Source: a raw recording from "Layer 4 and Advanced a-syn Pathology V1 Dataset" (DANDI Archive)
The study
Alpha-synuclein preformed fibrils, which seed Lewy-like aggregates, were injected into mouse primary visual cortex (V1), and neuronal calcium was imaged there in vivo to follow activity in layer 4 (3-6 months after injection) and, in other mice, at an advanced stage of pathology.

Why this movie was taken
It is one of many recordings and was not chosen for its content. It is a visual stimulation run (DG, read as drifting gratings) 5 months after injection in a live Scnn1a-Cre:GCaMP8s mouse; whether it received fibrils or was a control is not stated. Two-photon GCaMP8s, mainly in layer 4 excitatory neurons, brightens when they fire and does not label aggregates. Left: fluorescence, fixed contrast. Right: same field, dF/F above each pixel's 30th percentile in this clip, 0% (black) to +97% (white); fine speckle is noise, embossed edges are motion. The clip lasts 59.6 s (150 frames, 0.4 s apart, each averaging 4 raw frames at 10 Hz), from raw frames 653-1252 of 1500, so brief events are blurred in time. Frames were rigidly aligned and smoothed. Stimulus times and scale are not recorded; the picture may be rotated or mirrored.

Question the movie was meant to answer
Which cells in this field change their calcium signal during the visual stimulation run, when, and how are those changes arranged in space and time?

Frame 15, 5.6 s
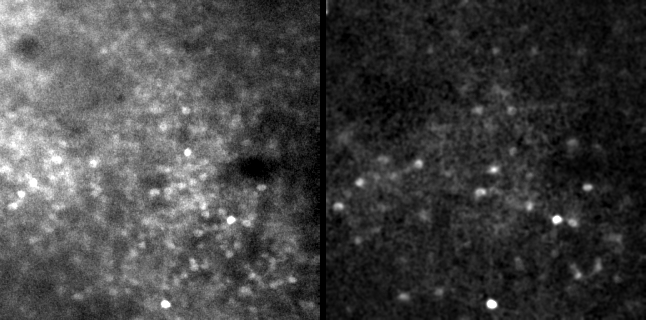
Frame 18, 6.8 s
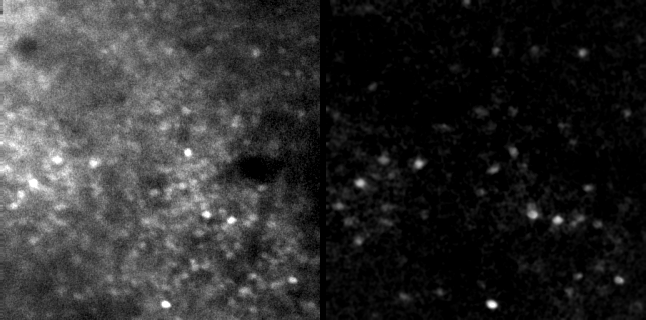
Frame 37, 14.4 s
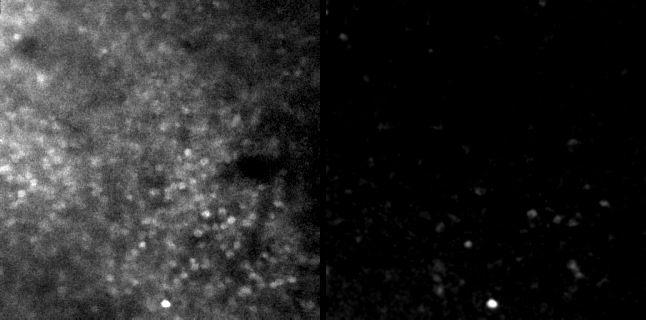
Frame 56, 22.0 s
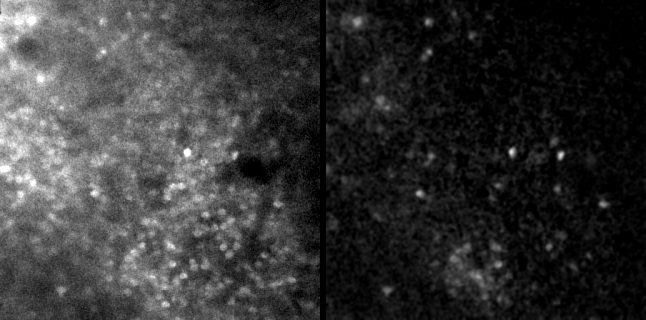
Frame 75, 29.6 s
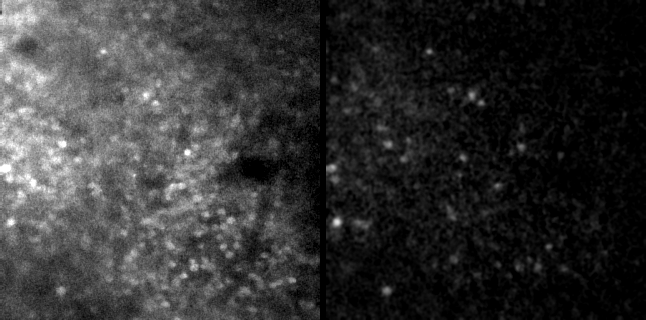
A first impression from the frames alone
One neuron switches between long active and quiet states, with onsets about 17-19 s apart. Seen: it is on from 2.4 to about 12 s, from 21.6 to about 30 s and from 38.8 s to the end, with abrupt onsets and a partial recovery from 34.0 s. It is a dark spot in the haze at 0.0 and 38.0 s, so its quiet level lies below its percentile baseline. Known: GCaMP8s decay is far too short to hold a signal for 10 s without continued calcium entry. Inference: repeated stimulus sequence, slow network state, intrinsic plateau firing or altered calcium handling. The third bout lasts at least twice as long as the others, which argues against a strict stimulus clock.

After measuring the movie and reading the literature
Bright neuron's flat "on" state is display clipping
One very bright nerve cell in mouse visual cortex does have three spells of raised activity, but its flat "on" level comes from the picture reaching its brightest setting; underneath, all three spells contain separate rising and fading calcium signals on a slowly changing raised level that many other cells also show.

First, what could not be tested: the cause. Stimulus times, running, pupil, treatment, aggregates and raw frames are unavailable.

What is seen is a real, very active neuron. In the left panel it rises sharply at 2.4 and 21.6 s, gradually at 38-40 s, with a partial rise near 35 s, so the reader's bout times hold. Sideways movement and haze explain little; axial motion was not measured.

The flat "on" level is not real. This is the most clipped of 192 cells: half of its pixel-frames sit at the left panel's brightness limit. The right panel was computed before that limit. Fluorescence rebuilt from it shows separate peaks in 3 of 3 full bouts: about 2.4 and 6.4 s; 22.4 and 26 s; 40.4, 46.8, 56.8 and 58.4 s. Pixels on the cell's edge that never clip agree independently: within bouts they follow the rebuilt trace (r=0.75-0.82) better than the clipped core (0.45-0.51). In a paired test, the longest run above half-range falls from 14.8 to 3.6 s, from near the top of the field to below 153 of 192 cells. All 8 heavily clipped cells shorten, against 12 of 117 unclipped cells.

Some results go against calling the cell wholly ordinary. At 20% of range it stays raised for 21.2 s, and only 9 of 192 cells do so longer. Its time to half (2.8 s) exceeds the field median of 2.0 s, though 26 cells are slower. Its autocorrelation at 15-20 s is the highest of 192 (p=0.034), but it was chosen for that pattern and there are only two intervals. A mixture test I first cited is withdrawn: most cells prefer two components.

Cells raised for 20 s or more occur in all five other movies, most often in this mouse's spontaneous run (44 of 165). The likely same cell there shows no switching. Repeated firing could supply the raised floor, given the indicator's fast published decay; this is inference. Gratings and brain state remain undivided: the cell's own 4 s locking failed (p=0.07).

Data handling matters. The fixed contrast made the plateau; averaging four frames blurs and merges brief events; the 60 s excerpt of a 150 s run limits any statement on periodicity; the 30th-percentile baseline hides the quiet level and makes the "dark spot".

The nearest paper opened, on jGCaMP8 (PMC10060165), covers grating transients in V1. Fibril work (PMC8643497) found larger transients with unchanged kinetics. Nothing new is established. I hold the clipping explanation of the flat level at about 95%, and ordinary clustered firing beneath it at about 75%.

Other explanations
1. Repeated grating responses (about 40% as driver of the bouts). For: multiples of about 4 s appear in onset or global autocorrelation in all 5 grating runs; 4 s power beats the period-corrected null in 4 of 5 grating runs (not rec_16239071, p=0.16) and not in the spontaneous run (p=0.99). Against: that null is weak, since many other periods also pass and 3.0-3.2 s is stronger in the main movie; the spontaneous run also has a 16.4 s onset peak (0.16); no repeat lag in population activity; the cell's own 4 s lock is p=0.07. Alignment to stimulus cannot be run.
2. Slow brain state or running (about 35%). For: prolonged elevation most frequent in the spontaneous run (44/165). Against: this cell's highest correlation with any other is 0.45. Behaviour test cannot be run.
3. Intrinsic bistable or plateau firing (about 7%). For: raised floor, sharp onsets, single-cell timing. Against: no flat level in 3 of 3 bouts; not seen in the likely same cell earlier.
4. Altered calcium clearance or fibril pathology (about 5%). For: slower-than-median decay. Against: 26 of 192 cells are slower; no treatment, control or aggregate data.
5. Movement or neuropil (about 3%). Against: weak correlations. Axial motion was not measured.
Remaining about 10%: mixture.

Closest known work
NEAREST: PMC10060165 (passages opened): jGCaMP8 in mouse V1 with drifting gratings. Same: indicator, area, stimulus-evoked transients. Differs: layer 2/3, light anaesthesia, viral expression, 2 s stimuli. Decay there is far below 10 s, so the reader is right that continued calcium entry is needed. Left as new: nothing established; only the cause of this cell's raised floor is open.
PMC8643497 (passages opened): two-photon calcium imaging of cortex in fibril-injected mice. Same: alpha-synuclein seeding, single cells. Differs: striatal injection, 9 months; larger transients with unchanged kinetics; no two-level cells in passages read.
PMC5030095 (passages opened): locomotion modulates layer 2/3 and 4 V1 neurons. Same: layer 4 and state. Differs: no fibrils, behaviour recorded.
PMC7092962 (not opened; abstract opening in search): larger visual responses deeper, down to layer 4. Same: layer 4 V1 activity; differs: no slow bouts mentioned.

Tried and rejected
Flat plateau: rejected by rebuilt trace, never-clipped pixels and paired run lengths.
Mixture (BIC) test: withdrawn as evidence. For this cell two levels beat one by 45 (clipped) and 1.7 (rebuilt), but 171 and 167 of 192 cells prefer two by >10, so it does not identify switching; three components fitted the rebuilt trace best.
Strict 4 s lock of the cell: p=0.07; population period test unreliable.
Deconvolution: fits ran to zero baseline and put inputs in noise; not used.
Tracing the cell into rec_16239019: local match 0.25, below the chance-level 99.9th percentile of 0.42; rejected. Into rec_16239017: local match 0.63 at y=210, x=38, best in the field and as predicted; likely, not proven.
Positive control: the same run measure detects the long plateau in clipped data and leaves unclipped cells' runs unchanged (median 0).
Corrections to the first version: earlier run lengths compared different ROIs and thresholds, now replaced by a paired test; grating runs number five, not four.
Not runnable: full 1500-frame trace, stimulus, running and pupil alignment, axial motion, aggregate staining.

